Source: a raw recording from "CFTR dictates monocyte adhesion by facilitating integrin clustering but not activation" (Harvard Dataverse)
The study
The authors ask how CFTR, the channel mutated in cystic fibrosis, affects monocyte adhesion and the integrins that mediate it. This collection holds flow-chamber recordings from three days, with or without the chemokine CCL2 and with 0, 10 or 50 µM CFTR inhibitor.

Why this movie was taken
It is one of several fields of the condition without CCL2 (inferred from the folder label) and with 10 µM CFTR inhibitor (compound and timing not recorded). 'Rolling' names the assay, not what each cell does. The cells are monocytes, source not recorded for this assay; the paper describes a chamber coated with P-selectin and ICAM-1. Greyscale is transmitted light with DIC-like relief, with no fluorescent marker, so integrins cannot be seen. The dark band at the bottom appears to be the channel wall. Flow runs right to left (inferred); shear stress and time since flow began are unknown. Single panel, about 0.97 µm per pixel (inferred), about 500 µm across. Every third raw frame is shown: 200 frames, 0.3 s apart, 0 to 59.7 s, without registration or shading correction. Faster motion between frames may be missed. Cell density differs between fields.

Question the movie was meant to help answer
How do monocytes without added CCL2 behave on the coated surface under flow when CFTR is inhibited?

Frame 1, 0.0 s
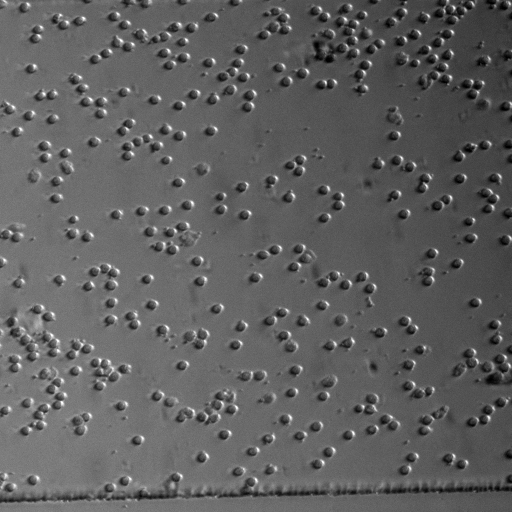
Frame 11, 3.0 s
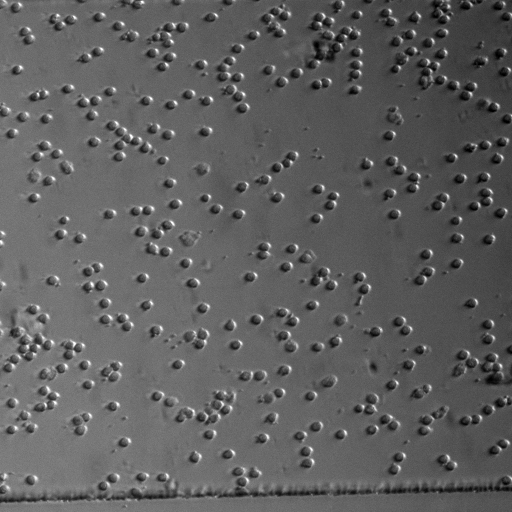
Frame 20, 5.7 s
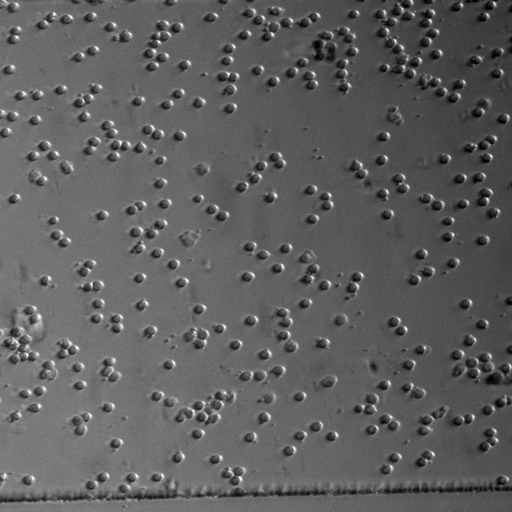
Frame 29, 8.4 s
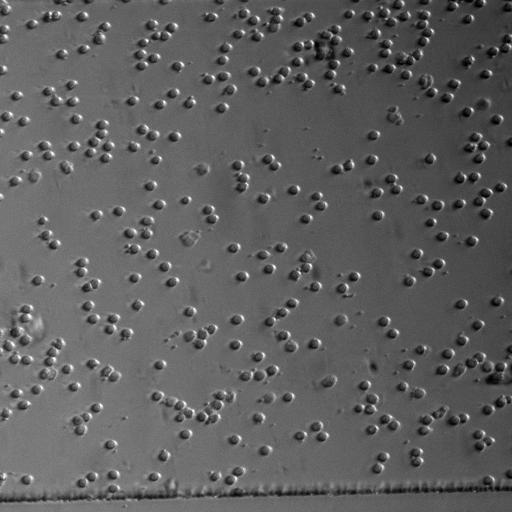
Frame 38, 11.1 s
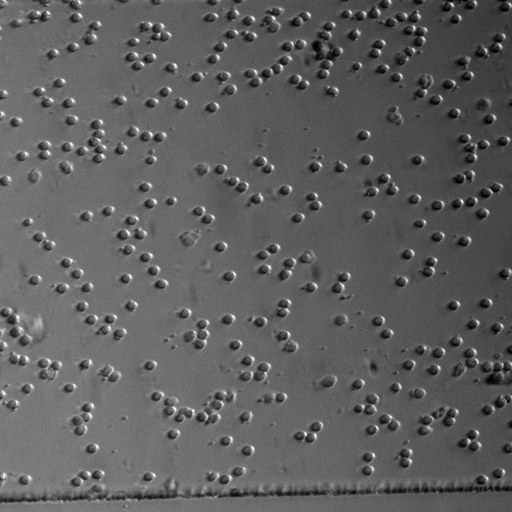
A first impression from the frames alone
Traffic between holding and rolling looks one-way: holds break, but no roller was seen to arrest for good. From the notes: about 60 cells are held from 0.0 s to the end, at least three held cells start to move, and no roller could be followed into a lasting arrest. Rollers that stop beside held cells leave within seconds. If rolling cells could arrest at a steady rate, a minute with about 155-235 rollers should show some arrests. Inference: holding was decided earlier, at low flow or first contact, or belongs to a pre-activated subset. A single held percentage would then report history before filming and not the response under flow, which affects how inhibitor conditions are compared.

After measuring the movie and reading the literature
Rolling cells stop in sister fields, not here
In this one-minute film a few stuck immune cells let go and none of about 200 rolling cells stopped for good, but in the two other films opened with the same label at least eight rolling cells did stop and stay, so sticking was not simply decided before filming.

The reader saw that held monocytes sometimes let go while no roller stopped for good, and inferred that holding had been settled before filming. The sighting stands for this field. The inference fails in its sister fields.

What could not be tested comes first. Shear, coating and time since perfusion began are not recorded, field 1 was not opened and the source paper could not be read. Nothing here shows why fields differ.

In this field about 60 cells sit still for the whole minute, while some 200 rollers, falling to about 156, move at a median of 2.8 um/s (scale inferred). None arrested for 20 s in 169.5 roller-minutes. Four held cells clearly left, only two of them after 20 s or more. On equal terms that is 2 to 0, which is no evidence of asymmetry on its own. One held cell slipped about 8 px and held again for 22 s, so recapture is possible even here.

The test lies in the two opened fields with the same label, no CCL2 and 10 uM inhibitor. I viewed every tracked arrest in them. Field 2 has 5 clear rollers that stop and stay for at least 20 s, plus 2 in crowds; field 3 has 3 clear plus 1 ambiguous, and one tracked case was false. So 2 of 2 sister fields meet the reader's own criterion for refutation. A no-inhibitor field has about as many. With CCL2 plus inhibitor, 52 were tracked from far fewer rollers and 11 of 12 sampled look real. Arrest is therefore open during filming, rare without chemokine and common with it, as the known cascade predicts.

Zero here against 8-11 there is only modest evidence that this field differs (p 0.012-0.04, chosen after looking). The stronger difference is in pausing: 2 pauses of at least 5 s, against 77 and 64. Most pauses occur beside another cell, so crowding matters, yet rollers with no neighbour show it too: 0 against 12 and 13 for similar exposure. Rolling here is also faster and steadier.

Late filming, higher shear or less ICAM-1 could each explain this. The other movie without arrests, 50 uM, is also a field 4 that thins out and barely pauses, but too few rollers were followed for its zero to mean much. Inhibitor at 10 uM is not the cause, since all three fields share it.

The practical point is narrow: in three fields of one condition on one day, pausing differed about 35-fold, so one field's held percentage should not stand for the condition.

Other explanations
(a) Holding is decided earlier, at first contact or low flow (the reader's view). For: main and 50 uM field 4 only lose holds. Against: 8-11 new lasting holds during filming in 2 of 2 sister fields. As a general account about 0.05; for field 4 alone about 0.2.
(b) Late field or depletion of arrest-prone cells. For: both field 4s lose rollers, while the four field 2/3 movies gain them, pause and arrest. Against: no timestamps, so field number as filming order is assumed; cells still enter main (76 crossings of x=440 in 60 s, against 68 in field 2); no pause trend between movie halves. About 0.3.
(c) Higher local shear, or less ICAM-1, in field 4. For: faster, steadier rolling. Against: shear is unrecorded and my attempt to measure free flow failed. About 0.35.
(d) Counting chance. For: only 8 clear arrests elsewhere, and main's upper limit (0.018 per roller-min) lies just below the clear-arrest rates in field 3 (0.021) and field 2 (0.026). Against: pauses differ about 35-fold. About 0.15.
(e) Arrests lost by tracking failure. Against: three methods agree in main and the same code finds arrests elsewhere. Under 0.05. The opposite error, false arrests, does occur (1 of 13 tracked in fields 2 and 3, 1 of 12 sampled with CCL2) and has been removed from the clear counts.
(f) Crowding: most pauses in fields 2 and 3 happen beside another cell (59 of 71 and 48 of 61) and several arrests involve contact or clinging debris. This explains part of pausing, but main has similar crowding (half its roller time has a neighbour) and isolated rollers show the same contrast.
(g) CFTR inhibition blocks arrest: not supported at 10 uM, since fields 2 and 3 are 10 uM and arrest about as often as the one no-inhibitor field. Untested at 50 uM (0 seen, 1-2 expected).

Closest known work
Nearest opened: PMC9692129 (passages), neutrophils on P-selectin with ICAM-1: flow drives beta2-integrin activation over minutes without chemokine, and it cites rolling-to-arrest within 30 s on P-selectin/ICAM-1/IL-8. Same: an established route to occasional chemokine-free arrest. Differs: neutrophils, and no measured traffic between rolling and holding. Left as new: only the per-field counts here (0 against 8-11 arrests) and the pausing contrast between fields of one condition.
PMC13685610 (passages): same group; says leukocytes roll on selectin and adhere firmly after chemokine. Differs: no per-cell kinetics in the passages seen.
PMC5291781 (passages): neutrophils held on P-selectin without chemokine show delayed force-dependent calcium signals. Differs: no counting of transitions.
PMC5663538 (passages): persistence of rolling on selectins. Differs: not arrest.
PMC3656870 (not opened; abstract): THP-1 arrests on VCAM-1 with MCP-1.
PMC13115945 (not opened; abstract): chemokine-independent melanoma arrest through VLA-4.

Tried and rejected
First track search gave four apparent arrests in main (tracks 400, 936, 716, 288); strips showed tracks jumping onto a held cell or dirt. A static-window search without a noise limit counted rollers as static. Chained phase-correlation registration followed the rollers and invented 2.6-7.8 px of drift; replaced by local registration on held cells for the two movies with real shifts. Patch-correlation holds over-count starts when a held cell is occluded (10 in field 2, 11 in field 3), so the track rule was used. Tracked arrests were 8 and 5 in fields 2 and 3; after viewing all of them, 5 clear + 2 in crowds and 3 clear + 1 ambiguous remain, which weakens my first p of 0.008 to 0.012-0.04. Free-flow speed could not be measured. Projection and averaging cannot make the result, since raw single-plane frames were tracked; keeping every third frame (0.3 s) does not touch stays of 5-20 s. The one-minute excerpt does matter: holds cut by its ends are censored and arrests in the last 20 s cannot count, equally in all six movies.

